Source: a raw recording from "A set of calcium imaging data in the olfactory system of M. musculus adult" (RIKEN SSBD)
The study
Two-photon GCaMP imaging in living adult mice, in sensory neurons, their axon terminals in glomeruli, and mitral/tufted cells. The collection compares activity during nasal airflow (natural breathing, artificial sniffing or continuous flow) and during odors at several dilutions.

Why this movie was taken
It is one recording of many, not chosen for its content, and may be uneventful. It shows mitral/tufted cells of the olfactory bulb (dendrites in glomeruli, inferred), with valeraldehyde 1:10000 and continuous airflow (both inferred from file labels); a companion recording uses periodic airflow, one artificial sniff per 0.6 s. Both panels show the same 509 x 24 µm strip. Top: gray GCaMP fluorescence, lightly smoothed. Bottom: dF/F against the mean of 41-46 s, blurred 4 µm: black no change, red +30%, yellow +80%, white +150% or more, blue -25%, cyan -50%. 188 frames, 0.106 s apart, each the mean of 3 scans, cover 41.0 to 60.8 s of a 315 s recording. Odor times are not recorded; the first of six presentations is inferred at about 48 s, and the odor may be pulsed. No breathing trace; no motion or bleaching correction, so movement can mimic dF/F changes.

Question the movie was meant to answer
Does fluorescence in this strip change around the inferred odor time under continuous airflow, and if so where, in which direction and with what time course?

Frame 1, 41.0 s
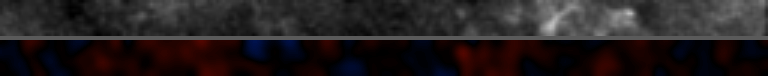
Mitral and tufted cells are the output neurons of the olfactory bulb, and this strip probably crosses their dendritic tufts in several glomeruli, since mouse glomeruli are typically 50-100 µm wide. In each glomerulus, sensory axons that share one odorant receptor release glutamate onto these tufts. Spikes and synaptic currents then admit calcium, which GCaMP reports, while periglomerular and granule cells inhibit the same neurons, so odors can raise or lower their calcium. From other work, nasal airflow alone can drive sensory neurons mechanically, and sniffing packages their input into rhythmic bursts. Continuous flow removes that imposed rhythm. The experiment asks whether dilute valeraldehyde, a five-carbon aldehyde, still recruits or suppresses particular glomeruli, and whether the response lasts or adapts.

About 7 s before the inferred odor, the cells appear to be at rest or in steady ongoing activity. One region holds brighter neurites, including a curved, process-like structure and a compact patch beside it; this may reflect denser or better-focused GCaMP-filled dendrites as much as higher resting calcium. The dF/F shows only weak, scattered rises and dips that do not follow those structures, consistent with noise or slight spontaneous fluctuation. This frame belongs to the reference period, so near-zero change cannot establish that the neurons are silent.

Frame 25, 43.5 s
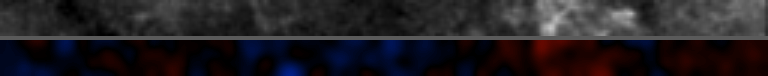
The tufts in the brightest region, around the curved process, probably share ongoing spontaneous activity. Their GCaMP signal rises together by about 11% at 41.2-41.4 s, dips by about 9% at 41.9 and 42.6 s, and is about 5% up again now. The change spans about 50 µm, close to one glomerulus, and the neighbouring tissue beyond the compact patch does not follow it: that tissue brightens by 6-8% around 42.3-42.5 s while this region is flat or dim. This amends my earlier reading that the fluctuations ignore structure.

In other work, gap junctions and glutamate spillover synchronize mitral and tufted cells of the same glomerulus, and external tufted cells burst without odor, which could produce such shared swings. The curved process stays in place to within about a micrometre, arguing against sideways movement, but small focus shifts could still contribute. Nothing is sustained, and the inferred odor is more than 4 s away, so this shows how large baseline variability is; a convincing odor response should exceed it or outlast it.

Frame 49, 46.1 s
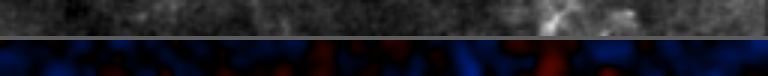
The tufts around the curved process keep fluctuating together without any imposed sniff rhythm: their GCaMP signal is raised by about 10% at 43.8-44.1 s, lowered by 10-13% at 44.5-44.6 and 44.9-45.0 s, raised again by up to 10% at 45.1-45.8 s, and now elevated only close to the process itself. These swings are about as large as the earlier ones, so they continue the same variability rather than adding a new response.

The tissue beyond the compact patch again keeps different time, brightening by 8% at 44.8 s while these tufts are dim and dimming as they recover. The tissue on the other side of the process brightens by only 3-6% over a wide stretch at 44.4 s, and a small neurite on that side lights up alone by about 12% at 44.5 and 45.4 s. Separate glomerular networks drifting independently would produce this; inhibition between glomeruli could favour opposite swings, but a few cycles cannot establish it. The different timing argues against a uniform loss of focus, though tissue tilt or deformation could still mimic parts of it. With the inferred odor about 2 s away, nothing sustained has begun.

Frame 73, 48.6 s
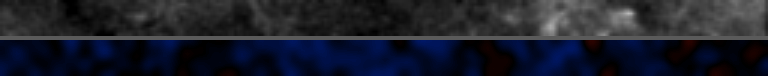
The tufts around the curved process produce a brief, synchronized calcium burst, the first event clearly above their earlier swings. Their GCaMP signal steps to 11-14% above reference at 46.3-46.6 s, reaches 25-27% on average and up to about 40% in the brightest dendrites at 46.7-46.9 s, and falls back to near reference within 0.2 s. It then stays mostly 5-12% low from 47.3 to 48.6 s. The strong rise fills about 50-60 µm and stops sharply at the tissue on either side, as expected if mitral, tufted and possibly external tufted cells of one glomerulus fire together and are then held down by local inhibition. That mechanism is a guess, and a drop this fast could include a brief focus change, although the process stays in place.

The burst precedes the inferred odor by about 1 s, so it is probably spontaneous; the same tufts burst in the periodic-flow companion nearly 3 s before its own odor response. No sustained excitation follows. Much of the strip is now dimmer, but only by about 2-5%, within baseline variation, so widespread inhibition cannot be inferred.

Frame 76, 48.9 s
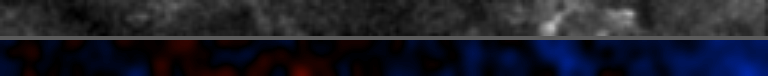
The tufts around the curved process and the tissue beyond the compact patch lose GCaMP signal together, each by about 10% at 48.8 s and 6-8% at 48.9 s, while the far half of the strip only returns to reference. These two neighbours earlier kept different time, so a shared dip across some 150 µm, probably more than one glomerulus, is new. If the odor has arrived, periglomerular and granule cells could be suppressing these mitral and tufted cells; a pause in ongoing firing would look the same.

The dip is no larger than earlier swings, though, and has lasted only about 0.2 s. The curved process also stands out more thinly as its surroundings dim, so a small focus or tilt change could contribute. The far half's return to reference weakens bleaching and strip-wide inhibition as explanations. No clear odor response, excited or suppressed, is established yet; persistence will be the test.

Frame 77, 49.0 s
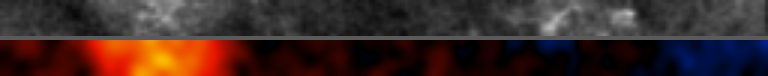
The mitral and tufted cell tufts of what is probably a single glomerulus, in the far half of the strip, fire together. Within one 0.1 s frame, their GCaMP signal goes from reference to about 50% above it in the core, with the brightest dendrites near 60%, across about 75-90 µm, falling off steeply at both sides. Fine structure also emerges in the raw fluorescence there. Such a fast, bounded rise suggests strong, near-synchronous input from sensory axons sharing one receptor, probably amplified by external tufted cells and dendritic coupling.

The timing, about 1 s after the inferred odor, makes this the best candidate yet for a valeraldehyde response. A spontaneous burst remains possible, since the tufts around the curved process produced one at 46.9 s, though smaller and narrower. Focus change is unlikely to explain so large and local a rise.

Those tufts have returned to reference, so their dip was transient. Only the tissue beyond the compact patch stays about 5% low, which is weak evidence for suppression.

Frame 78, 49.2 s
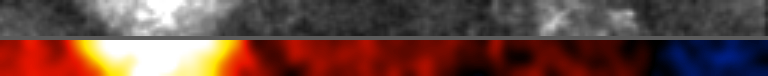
The tufts of the responding glomerulus are still being driven hard. Their GCaMP signal climbs from about 50% to at least 150% above reference in the core, where the scale tops out, and they are now the brightest tissue in the raw fluorescence. The responding zone widens only slightly, to about 100 µm, so the response grows mainly in strength inside one probable glomerulus. Repeated spiking under continuing axonal input would do this, although GCaMP's lag also prolongs the rise. At five or more times the average amplitude of the earlier burst, this strengthens the case for valeraldehyde.

The tissue at the end of the strip beside it rises too, to an even plateau of about 25% rather than fading with distance, so a weakly recruited neighbouring glomerulus explains it better than stray light. The middle of the strip gains about 16%, twice its largest earlier fluctuation, and so is probably joining in. A thin oblique neurite between the middle and the curved process begins to brighten, by about 10-15%. The tufts around the curved process gain only about 9%, within their baseline range. The tissue beyond the compact patch stays about 6% low while the rest rises, modestly strengthening the case for suppression there.

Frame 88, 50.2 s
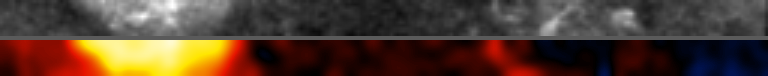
The tufts of the responding glomerulus are driven in two waves about half a second apart. Their core stays near the top of the scale until 50.0 s, which hides most of the modulation, but both unsaturated flanks climb to about 70% above reference at 49.4 s, sink to 45-50% at 49.6 s and return to about 65% at 49.9-50.0 s. The core then eases to roughly 95% by 50.2 s as input fades, adapts or meets growing inhibition.

Their neighbours keep the same time. The tissue at the end of the strip reaches 49%, 20% and 42% at 49.4, 49.7 and 49.9 s, and the middle 30%, 7% and 25%. A dimmer gap separates the middle from the bright glomerulus, so stray light explains it poorly and weak glomerular recruitment is likely. The thin oblique neurite beside the curved process, barely visible before, peaks near 30% at both waves and still holds about 20%; it is probably a dendrite belonging to a responding glomerulus. Breathing, pulsed odor or network rhythm could pace the waves despite continuous airflow.

The tissue beyond the compact patch does the opposite, 7-9% low in each wave and nearly recovered between them. Odor-recruited inhibition is plausible, and in other work about a third of mitral and tufted cells show odor-evoked suppression (PMC6597857). Tilt is less likely, because the nearby process and patch do not shift.

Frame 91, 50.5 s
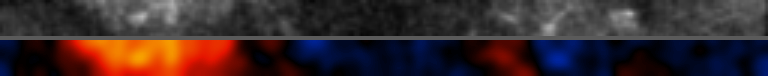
The tufts of the responding glomerulus are losing their drive: their GCaMP signal falls steadily from roughly 90% to about 40% above reference in 0.3 s. The core and both flanks fade together while the zone keeps most of its width, as expected if the cells of one glomerulus lose shared input. Halving this fast is plausible for GCaMP decay after firing drops sharply, so fading odor input or growing inhibition seems likelier than slow adaptation alone.

The tissue at the end of the strip returns to reference, and the middle settles 3-4% below it, within baseline range. A third wave, due around 50.4 s if the half-second rhythm continued, does not appear, which weakens a steady breathing rhythm as its source.

The oblique neurite beside the curved process is the last to fade apart from the main glomerulus, still about 10% above reference after peaking near 30%, so its cell shares the response but releases it more slowly. The curved process itself adjoins it with a dip of about 5%, a small swing of its own tufts. The tissue beyond the compact patch recovers from 7% to about 3% below reference, ending its dip as the excitation elsewhere ends.

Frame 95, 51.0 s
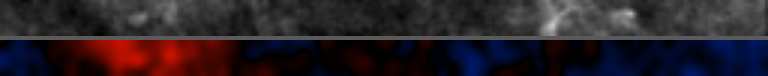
The tufts of the responding glomerulus keep winding down: their GCaMP signal falls from about 40% to 15% above reference by 51.0 s, slowing briefly around 50.6-50.7 s, near 30%, before dropping again. No new rise interrupts the decline, so indicator decay after firing has fallen is probably a large part of it, with some residual spiking possible. The core and flanks fade together, as expected if one glomerular network loses shared drive. The main event has lasted about 2 s, a transient response under continuous airflow, though without odor times the end of valeraldehyde delivery cannot be separated from adaptation or inhibition.

The middle is back at reference by 50.8 s and shows no lasting inhibition. Neither it nor the tissue at the end of the strip shows a renewed rise, further weakening a steady half-second rhythm, and the oblique neurite has also gone dark. The tufts around the curved process rise by about 10% at 50.8-50.9 s and subside, within their earlier swings.

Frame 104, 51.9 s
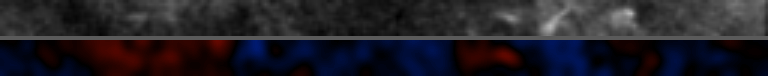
The tufts around the curved process fire a second brief burst while the responding glomerulus is still winding down. Their GCaMP signal jumps from reference to 12-16% above it on average, with the brightest dendrites near 25%, at 51.2-51.4 s across about 50-70 µm, then drops below reference by 51.6 s and to about 7% below by 51.8 s. It is roughly half their 46.9 s burst but ends in a similar undershoot, which fits self-limited bursting of one glomerular network checked by local inhibition. Having burst before the inferred odor, these tufts are probably not answering valeraldehyde.

The process looks thicker and more branched during the burst, then thin, as neighbouring dendrites brighten and fade around it; a small focus change could add to this. A small neurite beside it sharpens and rises about 10% at 51.9 s.

The responding glomerulus stays at 10-16% until 51.7 s, then eases to about 5%. This slower, uneven tail suggests some residual firing as well as indicator decay. The middle remains near reference, showing no joint recruitment.

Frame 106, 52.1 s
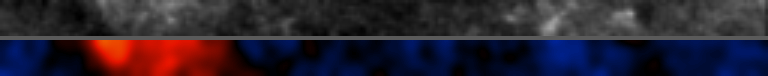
The tufts of the responding glomerulus are being driven again about 3 s after their first activation. Their GCaMP signal climbs from about 5% above reference to 9% at 52.0 s, then jumps to about 21% on average and 40% in the brightest dendrites within one frame. The rise fills most of the same zone with the same steep edges, and the raw fluorescence brightens there too, so the same glomerular network is probably being recruited by renewed axonal input. A second valeraldehyde pulse would explain this, but so would a rebound burst. Either way, the cells were not exhausted by the first response.

The rise is strongest near the flank facing the nearer end of the strip, whereas the first began strongest in the middle; different dendrites may lead this time. The end tissue, the middle and the tufts around the curved process stay about 4-9% below reference, so nothing else is recruited yet. Mild lateral inhibition could hold them down, but dips this small are within baseline range.

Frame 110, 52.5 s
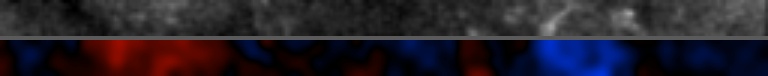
The tufts of the responding glomerulus get only a brief second drive. Their GCaMP signal stays near 20% above reference until 52.2 s, then fades across the whole zone to about 10% by 52.5 s. This suggests a short volley followed by indicator decay, so my earlier "driven again" fits a small burst better than a repeat of the first response; a weaker odor pulse remains possible.

Meanwhile the tufts between the curved process and the compact patch sink from about 5% to 13-14% below reference by 52.4 s and stay there. The dip fills their usual 60 µm or so with sharp edges. It is only slightly deeper than the undershoot after their 46.9 s burst and their baseline dip at 45.0 s, so it may be one more pause in ongoing firing, which the reference level includes. Inhibition recruited by their own burst or by the other glomerulus could cause it. The process remains visible and thin as its surroundings dim, so a focus shift could contribute. The tissue beyond the patch brightens about 5% at 52.3-52.4 s, then returns to reference.

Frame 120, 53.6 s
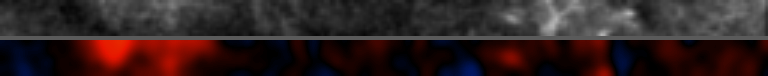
The tufts around the curved process come out of their pause abruptly. Their GCaMP signal is 15% below reference at 52.7 s, recovers unevenly, and between 53.2 and 53.5 s rises from 7% below to about 10% above. They had been below reference since 51.6 s, so the dip lasted about 1.6 s, their longest so far, as a temporary halt in ongoing firing would, and it did not end in a full burst. The process regains the thick, branched look it had during the 51.2 s burst: neighbouring dendrites may be refilling with calcium, though a focus shift could produce a similar change.

The tufts of the responding glomerulus never return fully to reference. After a small rise to about 12% at 52.9 s and a fall to 4%, they climb to about 14% at 53.5-53.6 s, reaching a third above reference on the flank toward the nearer end of the strip, the same flank as at 52.1 s. Repeated weak volleys from residual odor input or network rebound are plausible. The middle's brief 5% rise at 52.8 s does not repeat, giving no sign of sustained recruitment.

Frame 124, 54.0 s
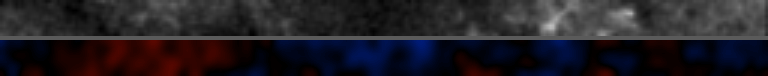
The tufts of the responding glomerulus finish another short volley. Their GCaMP signal falls from about 14% above reference to 12% at 53.7 s, then about 6% by 53.9 s, where it levels off. The flank toward the nearer end of the strip loses the most, leaving a low, even elevation across the zone. A brief input followed by indicator decay would produce this, with weak residual firing probably holding the tufts just above reference. The small peaks at 52.1, 52.9 and 53.6 s are about 0.7-0.8 s apart, so breathing, pulsed odor or network rebound could be pacing them, but three weak events cannot establish a rhythm.

The tufts around the curved process stay within about 5% of reference, so leaving their pause still leads to no burst. The tissue beyond the compact patch dips about 8% at 53.8 s and recovers, while the middle dims by only about 4% at 54.0 s. This different timing argues against one strip-wide inhibition, and both dips are within baseline range.

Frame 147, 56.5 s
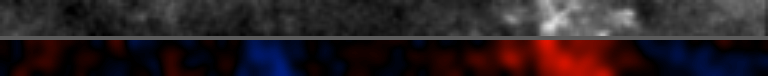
The tufts around the curved process alternate between pauses and bursts while the responding glomerulus goes quiet. Their GCaMP signal drops to about 13% below reference at 54.5 s and 15% below at 54.9 s, matching their deepest dip at 52.7 s, and is nearly recovered at 55.2 s. It is about 9% above at 55.6 s, 13% low again at 56.0 s and 19% above at 56.5 s, with the brightest dendrites near 27%. No full burst preceded the 54.5 s dip, only a 10% rise about 1 s earlier, which weakens my idea that bursts recruit the inhibition behind the pauses. An intrinsic rhythm, perhaps in external tufted cells, is plausible, but the intervals are irregular. The process is thin in the dips and thick and branched in the rises, yet it does not shift and the tissue beyond the patch does not follow, so other dendrites brightening around it explain this better than movement.

The responding glomerulus lingers at 2-9% through 55.0 s, touches reference at 55.2-55.4 s, rises again to about 8% at 55.7 s, and is at reference by 56.5 s. No third strong volley is seen. The valeraldehyde candidate response has therefore largely ended, about 7 s after onset.

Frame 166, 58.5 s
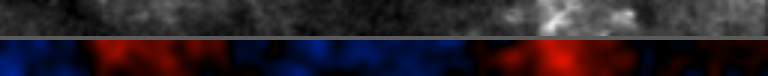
The tufts around the curved process stay active, giving a run of separate bursts. Their GCaMP signal peaks near 21% above reference at 56.6 s, falls to about 4% by 57.0 s, rises to 11% at 57.3 s and returns to reference at 57.5-57.6 s. It then jumps to about 16% at 58.0-58.1 s, drops to 5% and rises again to 16-17% at 58.4-58.5 s, each time with the brightest dendrites near 25%. No steady plateau links these events, so repeated bursting of one glomerular network fits better than slow indicator decay. The tissue beyond the compact patch does not follow, which argues against uniform movement.

The tufts of the responding glomerulus are at most weakly recruited. Their signal averages about 7% above reference at 56.8 s, fades to 3-6% by 57.1-57.5 s, lies 2-4% below reference at 58.1-58.3 s, and returns to 8% by 58.5 s with some dendrites near 19%. The zone keeps its usual extent, so brief spontaneous bursts, residual odor or breathing-linked drive are possible, but these rises only slightly exceed the largest fluctuations before odor. Both networks rise at 58.5 s while the middle and strip end sit about 6% low; one coincidence does not establish coupling, since at 56.6-56.8 s one was falling as the other rose.

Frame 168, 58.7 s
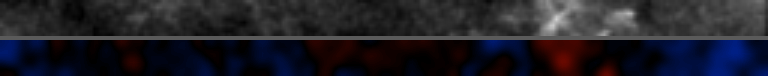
The tufts of both active glomeruli lose their shared rise within 0.2 s. In the responding glomerulus, GCaMP signal falls from about 8% above reference to 4% at 58.6 s and is at reference by 58.7 s. The tufts around the curved process drop from 16% to about 5%, and only those next to the process stay clearly raised.

A short burst ending in both networks could do this, and a rise this small can clear in two frames without implying unusually fast calcium removal. As the two fall, the middle goes from about 6% below reference to slightly above it, and the tissue beyond the compact patch sinks from reference to about 7% below. Both shifts are near the ordinary frame-to-frame variation of those regions, so they establish neither inhibition passing between glomeruli nor tissue tilt. No sustained response resumes.

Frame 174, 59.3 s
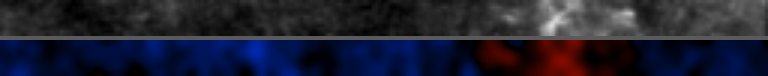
The tufts around the curved process give another short burst. Their GCaMP signal stays about 6% above reference through 58.9 s, falls to 1-2% at 59.0-59.1 s, jumps to about 16% at 59.2 s across their usual 60 µm or so, with the brightest dendrites above 20%, and is down to about 8% at 59.3 s.

The middle and the tissue beyond the compact patch move by only a few percent, from about 3% above reference at 59.0 s to 2-6% below at 59.2 s. That is within their usual variation, and across the recording neither consistently opposes the tufts around the process, so lateral inhibition and tissue tilt are both unsupported here. The process looks thin in the dip and thick and branched at the rise, as it would if dendrites around it brighten; it does not shift, though a small focus change could add to the effect.

The responding glomerulus stays near reference, then sinks about 6% below it with most of the strip, so it shows no renewed valeraldehyde response.

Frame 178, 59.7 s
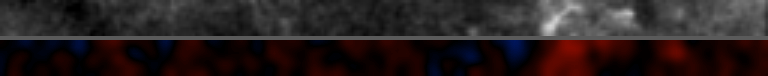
The tufts around the curved process keep firing at a lower level. Their GCaMP signal, halved from its 59.2 s peak, does not fade further but holds at about 8-12% above reference from 59.3 through 59.7 s, with the brightest dendrites at 14-20%. Continued spiking would do this, since indicator decay alone would have returned the signal toward reference. The process thins again by the end while the tufts remain raised, and the tissue beyond the compact patch brightens by about 4% instead of opposing them. Both weaken the case for simple tilt or focus change, without excluding movement.

The tufts of the responding glomerulus rise from about 6% below reference at 59.3 s to about 6% above by 59.6 s and are near 2% by 59.7 s. The rise has the usual extent, so a brief volley is possible, but it is no larger than this region's fluctuation before odor. It is therefore weak evidence for spontaneous bursting, breathing-linked drive or residual odor input.

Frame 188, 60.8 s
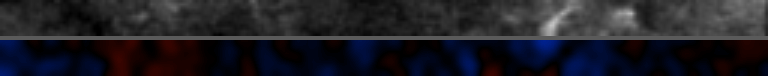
The tufts around the curved process end their run of activity. Their GCaMP signal peaks at about 18% above reference at 59.9 s, with the brightest dendrites near 30%, then steps down through 13%, 9% and 2% to about 4% below by 60.3 s, and stays about 5% low. A burst followed by a pause would look like this, and a fall spread over 0.4 s is not too fast for calcium clearance and GCaMP decay. The process goes from thick and branched to thin as the dendrites around it fade, so a focus change is not needed, though it cannot be excluded.

As these tufts drop, the responding glomerulus averages about 4% above reference at 60.3 s, loses this by 60.5 s, and is 2% up at 60.8 s, all within its fluctuation before odor. The middle stays near reference.

The strip thus shows one strong, localized, roughly 2 s excitation from 49.0 s, probably to valeraldehyde, with weaker recruitment of neighbours, a small brief dip beyond the compact patch, and then weak fluctuations. No suppression lasts. Only repeated presentations could confirm the odor link.

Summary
Mitral and tufted cell tufts receive glutamate from sensory axons in each glomerulus, where local interneurons inhibit them; GCaMP reports the resulting calcium. Glomerular identity is inferred here. Before the inferred odor, the tufts around the curved process fluctuated together by about 10% and burst to 27% on average (40% at most) at 46.9 s, so activity occurred without any visible sustained drive. At 49.0 s, tufts across about 75-90 µm, probably one glomerulus, rose to about 50% within one frame. Their core reached at least 150% by 49.2 s and stayed near that until 50.0 s, but its unsaturated flanks show two waves, at 49.4 and 49.9-50.0 s. It fell to 40% by 50.5 s and 15% by 51.0 s, as expected when strong shared input fades and indicator signal decays. The end of the strip (49% and 42%), the middle (30% and 25%) and a thin oblique neurite (about 30% both times) followed the same two waves. Afterward the responding glomerulus gave only small volleys, the largest averaging 21% at 52.1 s, while the tufts around the curved process alternated between rises of 9-21% and dips of up to 15% until 60.3 s.

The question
Yes: fluorescence rises strongly in one bounded zone about 1 s after the inferred odor, peaks at 49.2-50.0 s in two waves, and is down to about 5% by 51.9 s, with a weak tail until about 55 s. Size, sharp edges and emerging raw structure make neural excitation much likelier than movement. Neighbouring tissue joins for about 1 s. The tissue beyond the compact patch dips by 5-6% on average from 49.0 to 50.6 s, more than in any other stretch of that length, so brief weak suppression is likely but lasting suppression is not shown. The periodic-flow companion supports an odor cause: the same zone, its neighbours and the oblique neurite respond from 48.6 s in waves 0.6 s apart, and the tissue beyond the patch falls by about 16%. Without odor times, blank trials or repeats, valeraldehyde is still the probable, not proven, cause, and adaptation cannot be separated from the odor ending. Before odor, the companion swings with every sniff in most of the strip, whereas this recording lacks that rhythm, as expected if airflow itself drives part of the activity.

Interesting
The tufts around the curved process burst repeatedly, at 46.9, 51.2-51.4, 56.6, 58.0, 58.4, 59.2 and 59.9 s, with dips near 52.7, 54.9 and 56.0 s. External tufted cells, which burst spontaneously in slices (PMC5776129), may drive them. I am fairly confident this is mostly real activity: the process does not shift, the nearby patch does not change sharpness with it, and the tissue beyond does not follow. A local focus change is not excluded; a red structural marker and glutamate or gap-junction blockers would help.

The whole response comes in two waves about half a second apart although airflow is continuous. The strongest core seems steady mainly because the scale tops out. A pulsed odor is the simplest explanation, with breathing as an alternative. Confidence in the waves is high, in their cause low; an odor sensor and a breathing trace would test it.

The tissue beyond the compact patch is strongly sniff-driven in the companion and dips during odor in both recordings. Inhibition from odor-driven glomeruli could silence an airflow-driven one. Confidence is moderate; blocking GABA receptors and repeating the presentations would test it.

The responding glomerulus reactivates weakly at 52.1, 52.9 and 53.6 s, and in the companion it follows individual sniffs more strongly until about 53.7 s. Residual odor or raised excitability could explain this. Its later rises, at 58.5 and 59.6 s, barely exceed its fluctuations before odor. Comparing event rates before odor, after odor and after clean-air blanks would distinguish these.

